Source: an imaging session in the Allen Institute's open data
# VIP interneurons that answer a field of dots but barely a patch

A small patch of moving dots, placed on or beside their receptive fields, left the VIP interneurons in this mouse's primary visual cortex (V1) almost silent. When dots filled the rest of the screen as well, all 34 of them responded. Only then did the direction of the small patch clearly matter to them. Yet large gratings shut the same cells down, so size alone was not what they favoured.

The other surprise came from the animal. When the wide field flowed from back to front, as it would for a mouse sliding backwards, the mouse tended to push forward on its wheel. VIP cells in the higher visual area RL singled out that same direction, even on trials when the wheel stayed still.

## The cells and the experiment

VIP cells, named for the vasoactive intestinal peptide they contain, are inhibitory neurons that mainly inhibit other inhibitory neurons. Their chief targets are somatostatin cells, which restrain pyramidal neurons and also inhibit VIP cells in return. Active VIP cells are therefore thought to release the local circuit from inhibition. Earlier work shows that in V1 they are recruited by locomotion and favour small, well-centred gratings (Dipoppa et al., 2018), and that they are excited by faint front-to-back gratings but suppressed by strong gratings (Millman et al., 2020).

Here, two-photon calcium imaging followed 132 clearly active VIP cells for 69 minutes in one adult male mouse, 111 to 223 µm below the cortical surface. There were 34 in V1 and 33, 38 and 27 in the anterolateral (AL), rostrolateral (RL) and anteromedial (AM) areas. Cells visible at two depths are counted once. The head-fixed mouse had no task and mostly sat, moving forward faster than 1 cm/s only about 4% of the time.

After receptive-field mapping and two minutes each of gratings, grey screen and darkness, the mouse saw 2,024 one-second displays of bright dots on a dark ground, half a second apart. The dots filled a central patch roughly 20° across, or the full field, or a patch and a surround moving in different directions. On most trials either all or 60% of the dots moved together. Horizontal directions are named by the usual convention for this screen, which faces one eye.

Activity is given as fractional change in fluorescence (ΔF/F). A response is the rise from just before the stimulus, and ± marks the standard error across trials.

The areas looked at different parts of the screen. The 18 V1 cells with measurable receptive fields lay a median of 14° from its centre, mostly on or just outside the rim of the patch. In 10 of them, a small grating in the field mainly suppressed the cell. Fields in AM and AL lay about 40° out, in the surround. Few RL cells could be mapped. Centre–surround questions can therefore be put only to V1, and even there the surround covered part of most receptive fields.

## V1 cells respond to the wide field and hardly to the patch

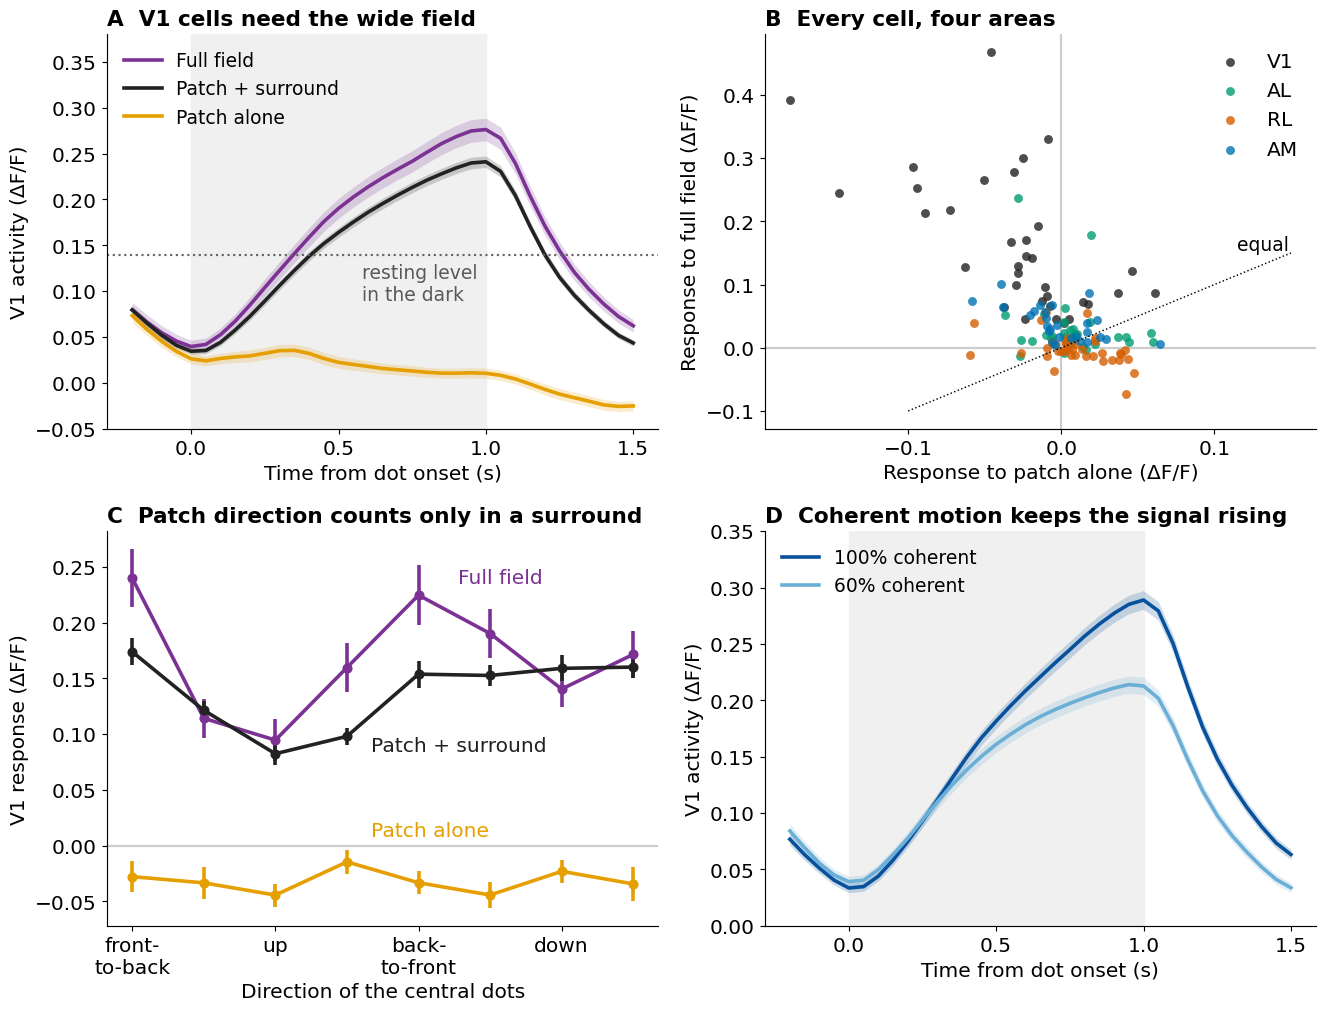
Full-field dots raised V1 cells by 0.163 ± 0.007 on average, and every cell responded more to them than to the patch alone (panels A and B). During the patch alone, the population drifted down by 0.030. That fall is mostly the fading of the previous response. When one lone patch followed another, the cells rose by 0.02, about an eighth of their full-field response.

These cells were far from silent at rest. In darkness they averaged 0.14. During the lone patch they sat at 0.02, while full-field dots carried them to 0.28 by the end of the second. The dot sequence thus swung them well below and well above their resting level. Inferred firing reached half its height by 0.2 s and was sustained, so calcium kept building throughout the display.

Movement enlarged the response but was not needed for it. With wheel and eye still, wide-field dots gave 0.11 and the patch gave nothing. The preference held throughout the session, and in 33 cells it survived full subtraction of the glow from surrounding tissue.

The wide field also delivers much more light than the patch, and dots with no common direction still gave 0.13. So the effective signal need not be coherent motion, and could be brightness or texture over a large area.

Placement may explain part of the preference, since V1 cells of all types favour large stimuli when these are off-centre (Dipoppa et al., 2018). It is probably not the whole story. The six or so cells whose fields were centred inside the patch also gave about 0.14 to the full field and only 0.02 to a repeated patch. There is no sign that the patch itself holds the cells down, for they were about as quiet in the gaps between displays. One guess is that they pool excitation over a wide area, against inhibition that lasts throughout the dot sequence.

## The patch's direction shows when a surround is present

With a surround present, 28 of the 34 V1 cells depended on the direction of the patch. With the patch alone, none measurably did (panel C). The embedded patch was shown more often, which widens the gap but does not create it. With equal numbers of trials, about ten cells were still tuned, and V1 activity identified which of eight directions the patch took on 23% of held-out trials with a surround and 12% without. Chance is 12.5%. None of the 98 cells in the higher areas was measurably tuned to the embedded patch.

The V1 cells largely shared one tuning curve. An upward patch gave 0.08 and a front-to-back patch 0.17, and for 29 cells the weakest direction was upward or up-and-forward. The dip for upward motion appeared under all four surround directions and persisted when the mouse was still.

A threshold would be enough to produce this apparent gating. Cells held below firing threshold cannot show the tuning of their input, and the surround may simply lift them into the range where they can.

Some of the tuning may concern position rather than direction. Mapped cells tended to prefer dots travelling from their receptive field towards the middle of the patch, more than their shared bias predicts (p = 0.008). They may be sensing whether dots enter or leave at the nearby rim. Yet each cell's tuning also resembled its tuning to the full field, which has no rim (median correlation 0.68). Both effects probably contribute.

## Conflict gives no boost, but coherence does

With gratings, V1 VIP cells respond more when centre and surround differ, which is thought to help a figure stand out from its background (Keller et al., 2020). A patch moving against its surround might be expected to do the same. It did not. Once the separate effects of the two directions were allowed for, not one of the 132 cells significantly preferred conflicting motion to uniform motion.

Sixteen V1 cells preferred uniform motion, and the V1 population favoured it by 0.033 ± 0.012. That modest advantage became uncertain on the calmest trials. It may reflect the absence of a rim rather than agreement, because patches moving 45° from the surround and directly against it both gave 0.13. Six V1 cells did show some dependence on this angle. The firm result is the lack of any general boost for conflict.

Agreement among the dots had a clearer effect. Fully coherent motion gave V1 responses 40% larger than 60% coherent motion (0.168 against 0.120), with 27 cells following that trend and one opposing it. The gain vanished when the central dots moved upward or up-and-forward, the cells' weakest directions. The two calcium signals rose together for about 0.3 s and then parted (panel D). Their difference reached half its final size at 0.7 s, but much of that delay is calcium accumulating, and in inferred firing it took about 0.4 s. An early drive from the appearance of dots may thus be joined, some 0.2 s later, by input from direction-selective neurons.

## Gratings shut V1 cells down even when the mouse stirs

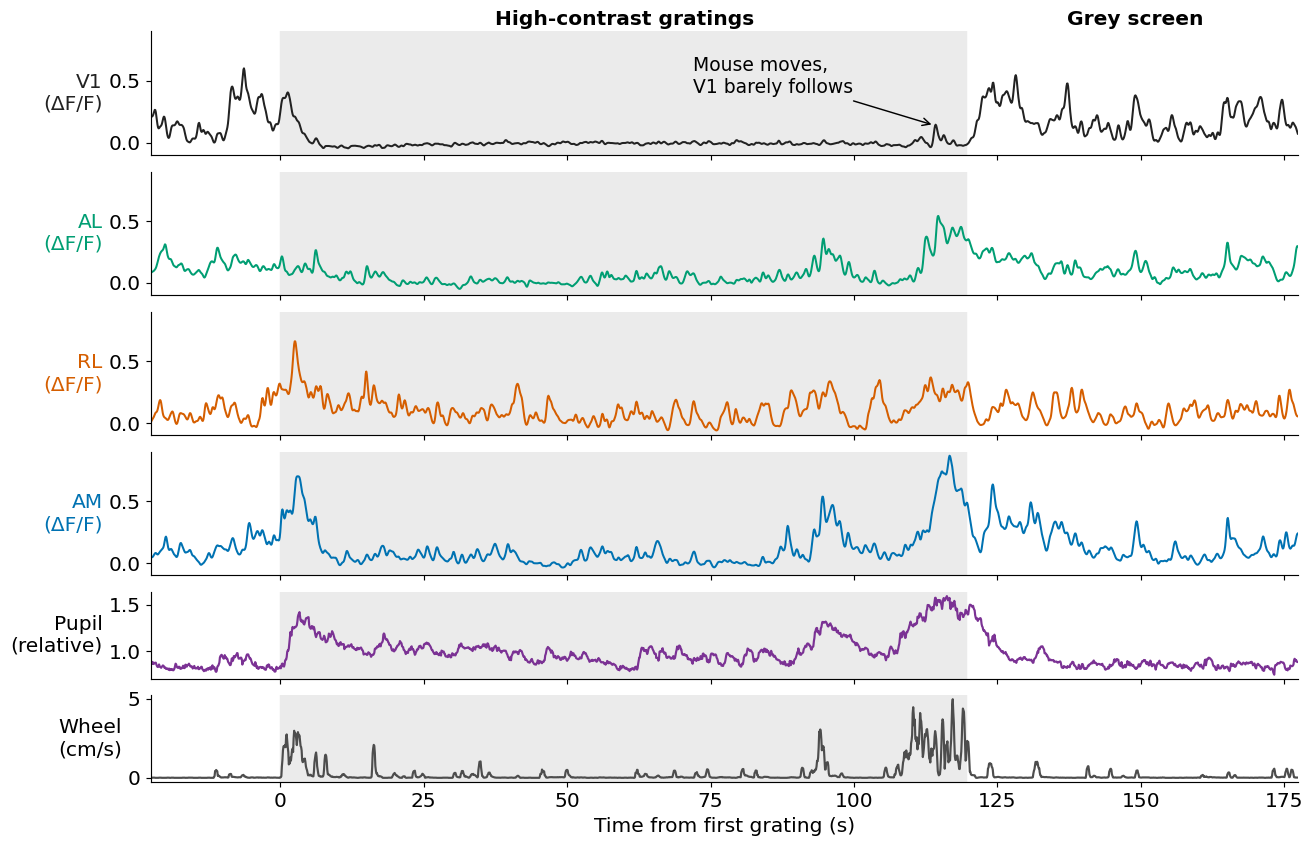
Large gratings at 80% contrast silenced the same V1 cells that wide-field dots excited. In 33 of 34 cells, inferred firing fell to less than half its level on a grey screen, and the median cell kept 7%. The silence bridged the gaps between gratings and lifted within a few seconds of the last one. It took about five seconds to set in, perhaps because the mouse moved during the first gratings, when V1 cells briefly rose.

Suppression by strong gratings is well known in V1. What stands out here is how unevenly the other areas shared it. Firing was halved in 14 of 33 AL cells, 5 of 27 AM cells and just 1 of 38 RL cells. Bouts of movement hid some of the suppression. While the mouse sat still, the share rose to about 60% in AL and 30% in AM, but RL remained spared.

The areas parted most sharply when the mouse moved. Earlier, during receptive-field mapping, movement had lifted V1 cells from 0.06 to 0.55, more than in any other area. During movement under established grating suppression, V1 averaged 0.01, with one brief peak near 0.15, while RL reached 0.22, AL 0.27 and AM 0.43. The arousal signal was evidently reaching visual cortex, and something in V1 overruled it. Somatostatin cells, which respond well to large, strong gratings in other work, are the likely cause, though none was recorded. This observation rests on only 13 seconds of movement, most of it in one bout.

## Back-to-front flow rouses the mouse and leaves a trace

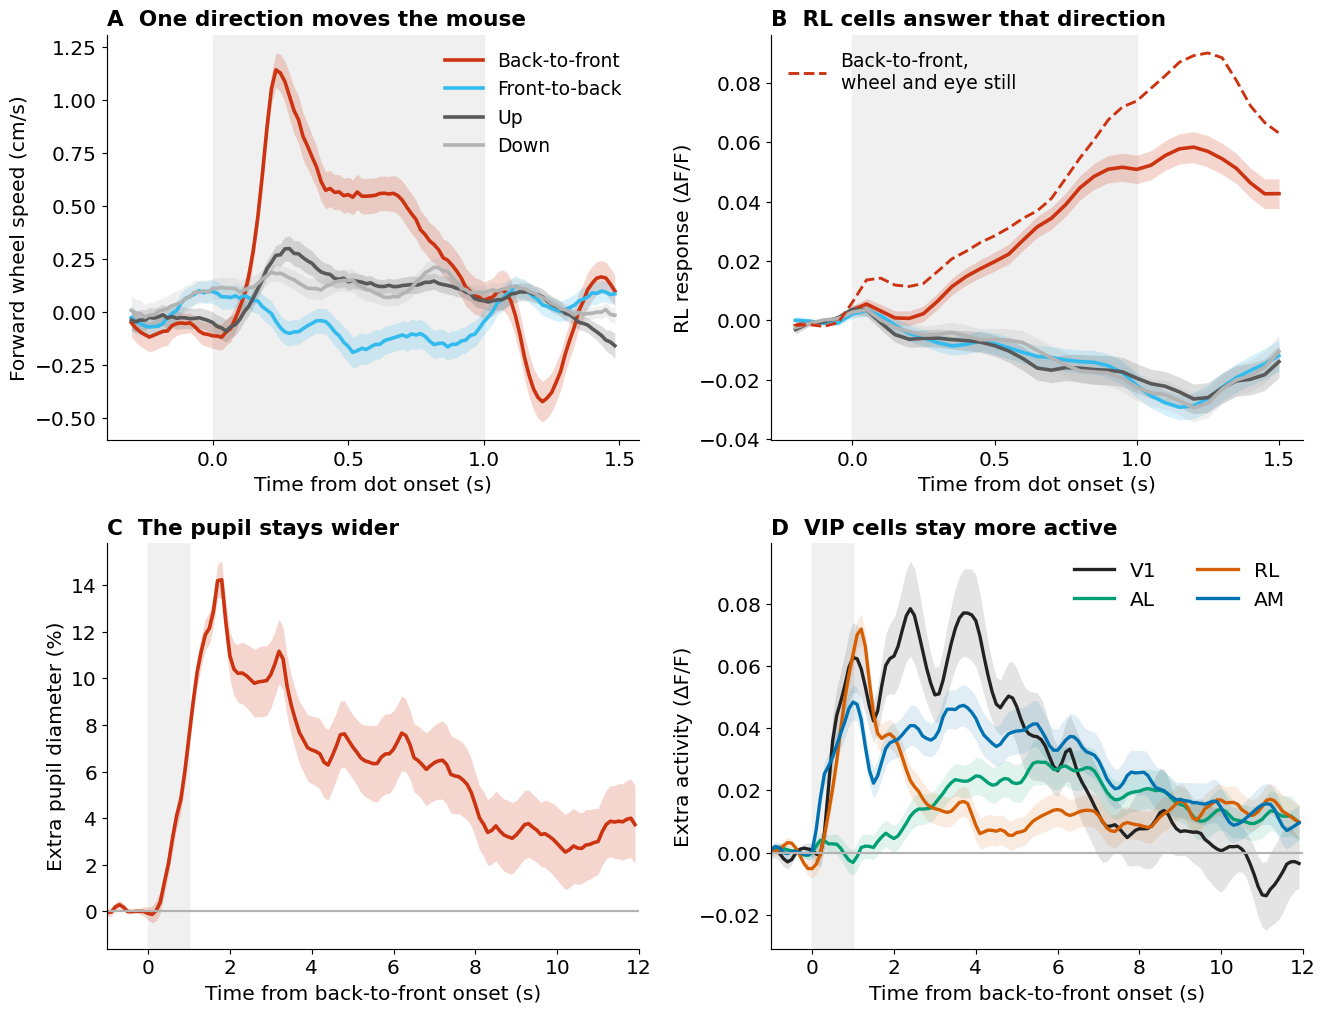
Wide-field motion from back to front set off a forward push on the wheel, beginning 0.15 s after the dots appeared (panel A). Forward speed exceeded 3 cm/s on 36% of these trials, against 7% for the other three main directions. The push was small, about half a centimetre on average, and was followed by a brief recoil when the dots vanished. Rapid eye movements occurred on 26% of these trials, against 2% otherwise. The lone patch had no such effect, and the push did not wear off, occurring on 36% of trials in the first half and 37% in the second. Front-to-back flow gave a much weaker nudge backwards. The push looks like a postural correction for an apparent slide, though that reading is a guess.

One second of back-to-front flow changed the cortex for much longer. Relative to other directions, the pupil was 14% wider at 1.8 s and still 7% wider at 6 to 7.5 s (panel C). Three to six seconds after onset, VIP activity was still raised by 0.052 in V1, 0.041 in AM, 0.025 in AL and 0.010 in RL (panel D). AL showed no net change during the stimulus and rose only afterwards. In V1, the response to the next wide-field display was 29% larger.

This lingering activity behaves like arousal. Among trials with comparable pupil size and wheel movement, it shrank by roughly three quarters or more in V1, AM and AL, and was no longer distinguishable from zero. Acetylcholine, which is known to excite VIP cells during locomotion, is a candidate carrier.

Other displays left a trace in V1 too, and it was the opposite of adaptation. Wide-field dots carried the cells to 0.15 after a lone patch, 0.24 after a wide field in one of the other three main directions, and 0.33 after back-to-front flow. Leftover calcium does not simply add to the peak, since a lone patch ended near zero whatever came before. Inferred firing rose in the same order, and repeating a direction did not weaken the cells. Recent activity may leave them more excitable, although the calcium indicator could exaggerate the effect.

## RL favours one horizontal direction, and AM splits between two

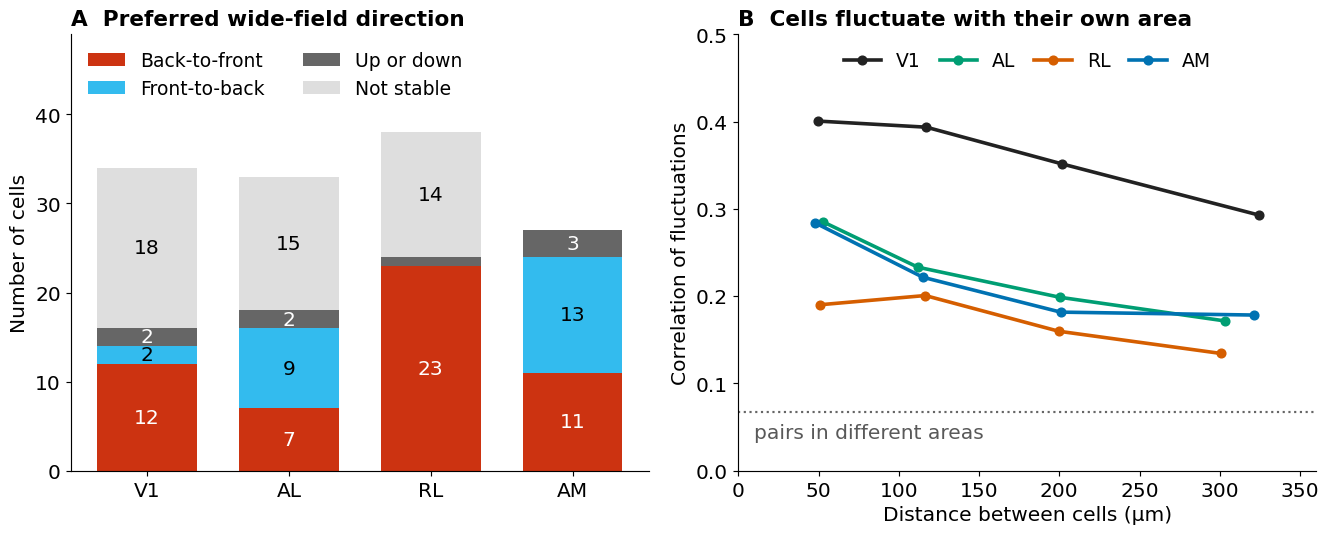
Averaged over directions, RL cells seemed to ignore wide-field dots. The average hid a sharp preference. Back-to-front flow raised them by 0.034, whereas front-to-back, upward and downward flow each lowered them by about 0.014 (previous figure, panel B). Among these four directions, 23 of 38 RL cells preferred back-to-front in both halves of the session, and none consistently preferred the opposite (panel A here).

Because this direction also moved the mouse, the cells might simply have been reporting movement. The evidence is against that. On the 60 back-to-front trials with wheel and eye still, the RL response was, if anything, larger, at 0.047. The pupil widened on those trials too, but allowing for both pupil and movement left RL's advantage for this direction nearly intact (0.043, from 0.048). The same allowance erased the back-to-front preference of the V1 population, although that too had persisted on still trials. RL's preference is therefore probably visual, while V1's cannot be separated from arousal.

The sign is unexpected. Direction-selective RL neurons in general are reported to favour front-to-back motion for faster gratings, a bias that depends on the retina (Rasmussen et al., 2020). VIP cells may draw on a minority input, or be inhibited by the majority. Dots may also engage RL differently from gratings, and the few grating trials here showed no back-to-front bias. RL cannot be said to launch the push, because its directional signal became detectable only at 0.3 s, after the wheel had begun to turn.

AM was organised differently. All 27 cells kept their preferred direction across the two halves of the session, with 13 favouring front-to-back and 11 back-to-front. Arousal probably contributed to the second group, of which only about 60% kept that preference once pupil and movement were allowed for. The two groups were intermingled and present at both depths. Even on blank screens, cells within a group fluctuated together more than cells in opposite groups (correlation 0.24 against 0.17, p = 0.01). This suggests two partly separate sets of inputs, one for each direction of horizontal flow.

## Each area's VIP cells act as a local group

Beyond what stimulus, pupil and wheel explained, VIP cells rose and fell with their neighbours (panel B). The mean correlation between pairs was 0.35 in V1, 0.21 in AL, 0.20 in AM and 0.17 in RL, against 0.07 between areas. In V1 it declined gently, from 0.40 within 75 µm to 0.29 beyond 250 µm. Similar coupling was present on blank screens and survived full subtraction of the surrounding glow.

A typical V1 cell produced about nine clear calcium transients a minute during the dots, each about 0.4 ΔF/F high and 0.75 s wide at half height. Cells elsewhere produced four to six. An average wide-field display lifted 40% of V1 cells clearly above their noise, compared with 12 to 20% in the higher areas.

That recruitment was very uneven. On 12% of trials fewer than a tenth of the V1 cells responded, and on 10% more than three quarters did. Independent cells with the same tuning would reach either extreme on fewer than 0.5% of trials. Changes in arousal contribute, and so, probably, do shared excitatory input and the cooperation among VIP cells described in other work (Karnani et al., 2016).

RL again stood apart. Its cells were the least coupled to other areas, and during mapping they followed the pupil only weakly (median correlation 0.23, against 0.52 to 0.58 elsewhere).

## What this suggests about the circuit

In this mouse, VIP cells carried a shared arousal signal, but each area combined it with its own visual rule. V1 cells were recruited together by wide fields of dots, most strongly coherent ones, and shut down by strong gratings. RL cells picked out the flow that accompanies backward movement or a turn, and AM cells divided the horizontal axis between them. If these cells release pyramidal neurons from inhibition, as they do in other experiments, then the same moving scene opens different areas at different moments.

All of this comes from one animal and one small field per area, so differences between areas are entangled with differences in where those fields looked. The most telling next test would be a well-centred patch inside a stationary surround of equal brightness. It would show whether V1's VIP cells need the scene to move, or only for there to be a scene.

